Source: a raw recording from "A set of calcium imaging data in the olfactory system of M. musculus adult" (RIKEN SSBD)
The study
Two-photon GCaMP imaging in the olfactory system of living adult mice (sensory neurons, their axon terminals in glomeruli, and mitral/tufted cells), comparing activity during nasal airflow and during odors at several dilutions.

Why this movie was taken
It is one trial of a concentration series with guaiacol, acetophenone and blank (no odor) trials. The mouse is tracheotomized, with artificial sniffing, one cycle per 0.6 s (inferred). GCaMP3 reports calcium in mitral/tufted cells of the olfactory bulb, inferred to be dendrites in glomeruli. Odor: guaiacol 1:100 (from the file label). Both panels show the same 493 x 24 µm strip, 0.66 µm per pixel, enlarged 3x. Top: fluorescence (gray). Bottom: dF/F against the mean of 48-53 s: black no change, red +30%, yellow +80%, white +150% or more, blue -25%, cyan -50%. 208 frames, 0.105 s apart, each the mean of 3 scans, cover 48.0 to 69.8 s of a 73 s recording. Stimulus times are not recorded; onset near 55 s is inferred from other trials, and the offset is unknown. The dF/F is blurred (4 µm), detector offset is not subtracted, and motion and bleaching are not corrected. No sniff trace is included.

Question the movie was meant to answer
Does mitral/tufted calcium signal change during this odor trial, and if so where along the strip, when and in which direction?

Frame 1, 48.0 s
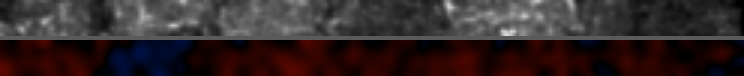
The movie shows a strip of olfactory bulb in which the apical dendrites of mitral and tufted cells probably branch inside a row of glomeruli. The brighter, finely textured territories, roughly 60-85 µm wide and parted by darker gaps, fit the size of mouse glomeruli. GCaMP3 brightness also depends on expression, so a bright territory is not necessarily an active one.

From other work, sensory neurons expressing the same odorant receptor converge on one or a few glomeruli, where they release glutamate onto these dendrites. Periglomerular and other interneurons shape the response, so an odor can excite one glomerulus's output cells and suppress another's. Airflow alone can also drive some sensory neurons, which are mechanosensitive. Here artificial sniffing sets that rhythm independently of the animal's breathing, and the trial asks what guaiacol adds to it.

At 48.0 s, about 7 s before the inferred odor onset, the dendrites are in their ongoing, pre-odor state. Calcium signal lies slightly above its 48-53 s mean along most of the strip, while the second glomerulus-sized territory from the left end sits modestly below its own. That territory may be between bursts of sniff-locked or spontaneous activity, but one frame cannot separate this from noise or slight tissue movement.

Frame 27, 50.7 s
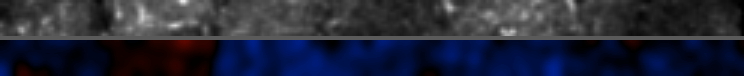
The output-cell dendrites already follow a regular pre-odor rhythm, with one full calcium cycle about every 0.6 s in every territory. The third territory, for example, peaks near 48.6, 49.3 and 49.9 s, rising about 5-8% above its mean and falling about 9% below it. The second territory cycles just as regularly but half a cycle out, peaking about 0.28 s after its neighbours, so at 50.7 s it is slightly above its mean while most others are below. The switch follows the territory's edges, so my earlier worry about noise is weaker. It supports these dendrites sharing one glomerular input.

Probably each artificial sniff drives airflow-sensitive sensory neurons. In tracheotomized rats, pulsed odorless air through the nose likewise imposes a slow rhythm on the bulb (PMC3027679). The second glomerulus may peak late through slower input or local inhibition. The period matches the inferred 0.6 s sniff, although without a sniff trace the locking is indirect. Rhythmic tissue movement is an unlikely cause, because the dendrites shift sideways by only about 0.1 µm across the cycle. There is no sustained rise or fall, so this is the baseline an odor response must exceed.

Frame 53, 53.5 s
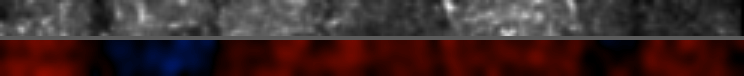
The output-cell dendrites keep their pre-odor rhythm, with no sustained response. The cycle repeats every 0.60 s without a missed beat: the second territory dips about 4-7% below its mean each time its neighbours peak, near 51.1, 51.7, 52.3, 52.9 and 53.5 s, and rises about 3-6% above it in between. This regularity strengthens the case for sniff locking.

The other territories share almost one phase. The first, third, fourth, fifth and right-end ones peak within about 0.03 s of each other, the right-end one with a smaller and less regular swing. Only the second is truly offset, by nearly half a cycle. A shared airflow drive to most glomeruli, with one glomerulus receiving later input or being inhibited as its neighbours fire, would explain this better than a uniform brightness change. The swings remain modest, within about 5-13% of the mean.

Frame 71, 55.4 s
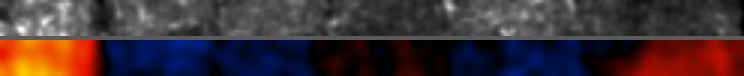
The output cells of the left-end glomerulus have probably begun responding to guaiacol. Through 55.1 s the strip keeps its regular 0.6 s cycle, with the second territory opposite most others. The left-end dendrites then climb from about 6% below their mean to 25% above it at 55.3 s and 50% at 55.4 s, far beyond their earlier 12% peaks, and the rise stops at the territory's edge. The right-end territory also rises to about 15-20%, twice its usual peak.

The timing fits the inferred onset near 55 s. Probably guaiacol-sensitive sensory neurons release more glutamate in these glomeruli, opening calcium entry into the dendrites. The left-end response is not purely guaiacol's, however: in this series' blank trial the same territory also jumps, at 55.7 s to nearly 50%, while the right-end one does not. Valve switching, altered flow or residual odor may contribute there.

The third and fifth territories, due for their usual peak, instead lie about 5% below their means. Lateral inhibition or a loss of their airflow drive could explain this. The second territory's dip is close to its usual phase. One frame cannot show whether any of this is sustained.

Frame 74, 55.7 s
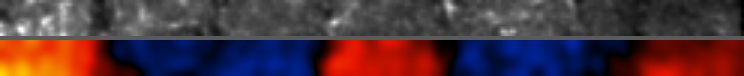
The output-cell dendrites of the fourth territory now join the response, about 0.3-0.4 s after the left-end glomerulus. They hover near their mean through 55.6 s, then jump to about 25% above it within one frame, across the whole territory and only to its edges. Such a shared, abrupt rise fits synchronous glutamate input to one glomerulus. In other work, odor-driven glomeruli start at different latencies within a sniff. Here the delay probably reflects weaker or later receptor activation, or early inhibition.

The left-end dendrites stay about 40-50% above their mean, sagging at 55.6 s before a small re-rise, and the right-end ones stay raised at about 15% after a slight fade. The response thus outlasts one frame, although indicator decay could sustain part of it.

The second territory, due for its peak near 55.6 s, stays about 5% below its mean, while the third and fifth sink to about 10% below theirs, as low as their usual troughs. All three have so far missed a peak of their airflow rhythm. Lateral inhibition or reduced sensory drive may be damping it, but less than one sniff has passed.

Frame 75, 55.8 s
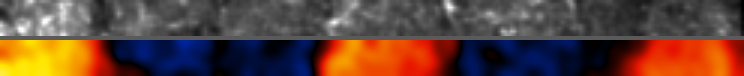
The output-cell dendrites of all three responding glomeruli take up more calcium together. The right-end ones go from a faded 15% to about 40% above their mean within one frame, with the raw GCaMP3 signal brightening too. The left-end dendrites climb from about 45% to 70%, and the fourth territory from 25% to 45%. Renewed rises mean fresh calcium entry rather than a lingering first transient.

This joint rise falls where the pre-odor rhythm predicts the next sniff's rise, with a peak due near 55.9 s. It is therefore probably a second volley of sensory input, carried by the next sniff, rather than recovery from brief inhibition. The first wave crested near 55.5 s, about 0.15 s after its sniff's usual peak, as if guaiacol reached the epithelium late in that sniff.

The second, third and fifth territories remain about 5-7% below their means; the third and fifth edge up with the sniff but less than usual. With one peak already missed, this favors damping by lateral inhibition or a loss of airflow drive. Such opposite, glomerulus-bounded changes argue against whole-tissue movement as the cause.

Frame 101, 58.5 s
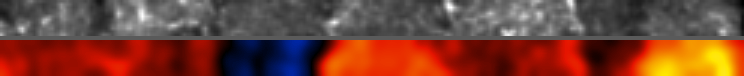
The three responding glomeruli now part ways, each in steps set by the sniff. The left-end dendrites peak at about 80% above their mean at 55.9 s, and each later sniff brings a smaller peak, about 73, 59, 46 and 40%, so the response decays with a time constant near 3 s. The fourth territory instead settles into swings between about 35 and 75%, and the right-end one builds up to swings between about 50 and 80%, both repeating every 0.6 s. Because these two stay active, the left-end fade is unlikely to mean odor offset. Adapting sensory input or growing local inhibition probably causes it; glutamate release onto mitral and tufted dendrites can itself adapt over successive sniffs (PMC8059884). In the blank trial the left end also jumps and partly fades, to a lower level.

The third territory stays about 5% below its mean and loses more than half its rhythm: its troughs remain as before odor but its sniff peaks barely reach the mean. This fits a loss of airflow-driven excitation or weak lateral inhibition.

The second and fifth climb above their means from about 56 s, to sniff averages near 12%, so my suggestion of lasting suppression there now looks wrong; they probably receive weak, late excitation.

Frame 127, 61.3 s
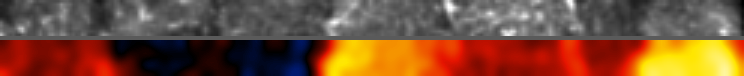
The fourth and right-end glomeruli hold a sustained response, with the sniff rhythm riding on it. Every 0.6 s their output-cell dendrites swing between roughly 35 and 75%, and 45 and 85%, above their means. Probably each sniff renews guaiacol-driven glutamate release before GCaMP3 calcium signal decays.

The left-end dendrites keep fading: their sniff peaks slip from about 28 to 18%, and their troughs reach the mean by 61.0 s. This level is now no higher than in the blank trial at the same time, so little guaiacol-specific excitation is left there. Faster fading, while others persist, again fits receptor adaptation or local inhibition.

The second territory still runs opposite to these glomeruli, but on a raised level: its sniff average is about 8-10% above the mean, easing to 5% by the last sniff, when it only dips to its mean. The blank trial shows no such rise, so weak, late excitation still looks right. The fifth climbs further, to a sniff average near 20%, and now peaks about 0.15 s later than before odor, as if odor-driven input had shifted its phase. The third stays about 5% below its mean with its small residual rhythm, so its weak suppression lasts.

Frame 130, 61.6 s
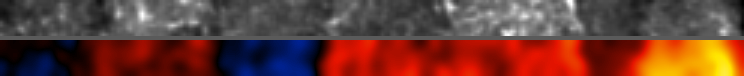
The output-cell dendrites pass through the falling half of a sniff cycle, which separates the glomeruli by how much calcium they retain between inputs. The fourth territory drops from about 60% to 25% above its mean, deeper than the 32-40% floor of its earlier troughs, so its drive may be starting to fail. The right-end one falls only from about 85 to 65%, as in earlier cycles. The left-end dendrites fall from about 18% to their mean, part of them slightly below. Their sustained component has therefore almost gone, leaving mainly a sniff-rhythm swing, which fits adaptation or local inhibition.

The second territory climbs from about 1 to 12% as these fall, supporting its opposite phase. The fifth holds near 25% when before odor it would be sinking with the others, in line with its delayed phase over the preceding sniffs; odors shift mitral/tufted phase in other work too. The third sinks to about 8% below its mean across its full width, so suppression there persists, with the trough following the shared sniff phase.

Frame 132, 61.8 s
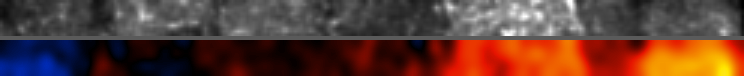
The glomeruli exchange roles within 0.2 s, which probably marks the end of odor drive rather than another ordinary sniff swing. The fourth territory's output-cell dendrites keep falling, from about 25% to 8% above their mean, just when their next sniff peak is due; that peak is missing. The left-end ones also fail to rise, sinking to roughly 9% below their mean, and the second territory drops back to its mean. Meanwhile the fifth climbs from about 25% to nearly 40%, its clearest excitation so far, and the third recovers from about 8% below its mean to 4% above, brightening in raw signal too.

The third's weak suppression therefore lifts here, as the fourth falls.

Odor offset would end the fourth's drive and could release its neighbours from inhibition; acetophenone trials of this series also lose their strong excitation at about this time, which points to a shared valve closure. The right-end dendrites still hold about 60%, short of their usual peak, so their drive is weakened but not gone. The fourth's fall, with a time constant near 0.3 s, is plausibly calcium and GCaMP3 signal clearing once input stops; GCaMP3 transients in beating heart cells decay in roughly 0.2 s (PMC4630588).

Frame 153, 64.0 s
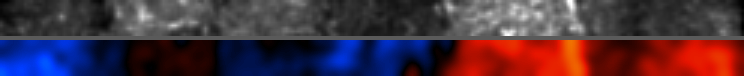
The left-end and fourth glomeruli have dropped below baseline and nearly lost their sniff rhythm, while the fifth holds its excitation. From 62.1 to 64.0 s, over about three sniffs, the left-end output-cell dendrites stay 15-19% below their mean and the fourth 3-10% below, each swinging by less than a quarter of its pre-odor rhythm. So airflow input now barely excites the glomeruli that guaiacol had driven, which makes odor offset near 61.7 s more likely. Lingering inhibition, calcium-activated potassium currents or adapted sensory neurons could do this. In the blank trial the left end returns to baseline without such a dip.

The fifth stays raised, swinging between about 25 and 43% with each sniff, perhaps released from inhibition. In other mouse bulbs, post-odor activity of mitral/tufted dendrites is inverted relative to the odor response (PMC13066794). The fifth's fine structure brightens in place, so a sideways tissue shift cannot explain it; a slight focus change is harder to exclude.

The right-end dendrites still swing, with peaks falling from about 58 to 44% and troughs from 39 to 26%, so they probably lose drive slowly. The third regains its full rhythm, between about 5% below and 12% above its mean, so its suppression has lifted. The second swings weakly around its mean.

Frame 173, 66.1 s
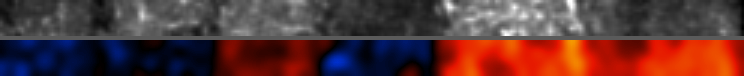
The strip keeps its airflow rhythm, with the odor's after-effects laid over it. Every 0.6 s the third territory's output-cell dendrites swing from just below their mean to about 9-14% above it. The right-end and fifth territories rise with them while the second falls, as before odor.

The left-end dendrites stay nearly flat at about 13-19% below their mean until about 65.4 s. Then the sniff rhythm reappears in them, and by 66.1 s their peak is only 6% below the mean, as if inhibition or adaptation were wearing off. The fourth recovers more slowly, at about 5-11% below its mean with little rhythm. Both had been excited by the odor, so their sniff-driven input probably remains weakened.

The fifth is different: it keeps a full sniff swing, between about 17 and 37% above its mean, on its raised level. Lasting excitation, or release from inhibition, fits such intact rhythm better than a sideways tissue shift would.

The right-end peaks range from about 48 to 35%, lower than in the preceding sniffs, consistent with fading drive, and they trail the third's by about 0.1 s.

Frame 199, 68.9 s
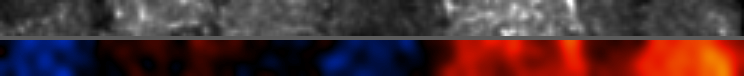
The output-cell dendrites have largely resumed their airflow rhythm, and after-effects still differ between glomeruli. The left-end and third territories peak together near 67.9 and 68.4 s, about 4% and 18-20% above their means, while the second dips below its own; by 68.9 s this has reversed, as before odor. The left-end dendrites fall about 6-9% below their mean between the latest peaks, close to their pre-odor troughs, so recovery from inhibition or adaptation is nearly complete.

The third now peaks higher than before odor, up to about 24% at 66.6 s, with troughs near its mean. Since it was suppressed during the odor, this may be a modest rebound.

The fourth just crosses its mean with these peaks, then sinks again, and the fifth swings between about 16 and 39% above its mean. Both therefore carry sniff input again, the fourth still weakly.

The right-end dendrites no longer fade but level off at about 34-49%. Their peaks, such as at 67.5 and 68.7 s, come nearly 0.2 s after the third's, although before odor the two rose together. Residual odor, persistent excitation or slow drift could hold them up, and lingering late input could delay them.

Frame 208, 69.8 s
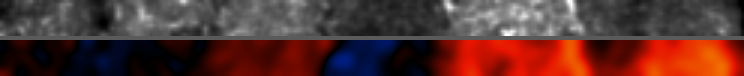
The output-cell dendrites end the movie in their airflow rhythm. The left-end, third, fourth and fifth glomeruli rise together at 69.1 s, sink by 69.5 s and rise again at 69.7 s, one 0.6 s sniff later, while the second again moves opposite. The left-end dendrites swing between about 7% above and 8% below their mean, essentially their pre-odor range, so recovery there is nearly complete. The fourth only touches its mean at these peaks and swings about half as much as before odor.

The right-end dendrites follow their own timing: they peak at about 42% near 69.2 s, after the third has begun to fall, drop to about 27% at 69.5 s, then regain about 40%. Before odor they rose with the others, so lingering input has probably delayed their phase, a lag also present over the preceding sniffs.

Overall, guaiacol probably evoked a fading excitation at the left end, beyond what the blank trial shows there, excitation lasting to about 61.7 s in the fourth territory and longer at the right end, weak late excitation in the second, and weak suppression in the third. The fifth rose gradually during the odor, stepped up near its end and stays raised; a slight focus change is not excluded.

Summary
Mitral and tufted cell dendrites, probably bundled in glomeruli, turn sensory glutamate release and local inhibition into calcium signals. From 48 to 55 s they cycled regularly every 0.60 s by about 5-13% around their means. Five territories peaked together and the second nearly half a cycle later. Airflow-driven input paced by artificial sniffing probably caused this, although no sniff trace confirms it.

From 55.3 s the left-end dendrites rose to about 50% and the right-end ones to about 20% above baseline. The fourth territory joined at 55.7 s. The left-end response peaked near 80% at 55.9 s and decayed over about 3 s, while the fourth and right-end dendrites swung with each sniff between about 35 and 75%, and 45 and 85%. The third was held about 5% below its mean and lost more than half its rhythm. The second and fifth rose weakly from about 56 s.

Near 61.7 s the fourth missed its sniff peak and collapsed, probably at odor offset. The left-end and fourth dendrites then lay below baseline with almost no rhythm, the third regained its rhythm, the fifth stepped up to about 25-43%, and the right end faded slowly to a plateau. By 69.8 s the left end had nearly recovered, the fourth had partly, and the fifth and right end were still raised.

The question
The signal clearly changes. Excitation appears at the left end and right end by 55.4 s and in the fourth territory at 55.7 s; 61.3 s shows strong excitation of the fourth and right-end territories after the left-end response has mostly faded. The second and fifth rise weakly, and the third falls weakly. At 64.0 s the left-end and fourth territories are below baseline and the fifth above.

The series' blank trial tests the attribution. Its fourth and right-end territories show no sustained rise and its second none, so guaiacol probably drives those. Its left-end territory, however, also jumps, to nearly 50% at 55.8 s, and stays about 15% up until about 62 s. Only the larger early part of the left-end response here, and the later dip, can be credited to guaiacol. Both trials are single, stimulus times are inferred, and detector offset was not subtracted, so percentages are approximate. Sideways tissue shift is too small to explain the lasting changes; a slight focus change is not excluded.

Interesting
1. The second territory peaks about 0.28 s after its neighbours, in the blank trial too. Airflow-driven input or local inhibition may give glomeruli different sniff phases. I am confident of the pattern, less of the cause. Record the sniff trace, change sniff frequency, stop the airflow, and image sensory terminals alongside.

2. The left-end response decays with a time constant near 3 s while the fourth and right-end ones persist, and this territory also responds in the blank trial. Receptor adaptation, growing inhibition, residual odor or a response to valve switching could contribute. The difference is clear; the mechanism is a guess. Compare sensory-terminal calcium or glutamate release with dendritic calcium, block presynaptic GABA-B receptors, and repeat blanks with fresh tubing and a pressure-matched valve.

3. After odor offset the excited left-end and fourth glomeruli fall below baseline and nearly lose their airflow rhythm, while the fifth steps up. Similar inverted post-odor activity is known in mouse bulb (PMC13066794). In the acetophenone trials the fifth is strongly excited and then falls below baseline, so its after-effect depends on the odor. Adaptation or lingering inhibition in some glomeruli and release from inhibition in others could explain this. Confidence in the pattern is moderate. Repeat with recorded valve times, varied odor durations and focus monitored by a calcium-independent marker.

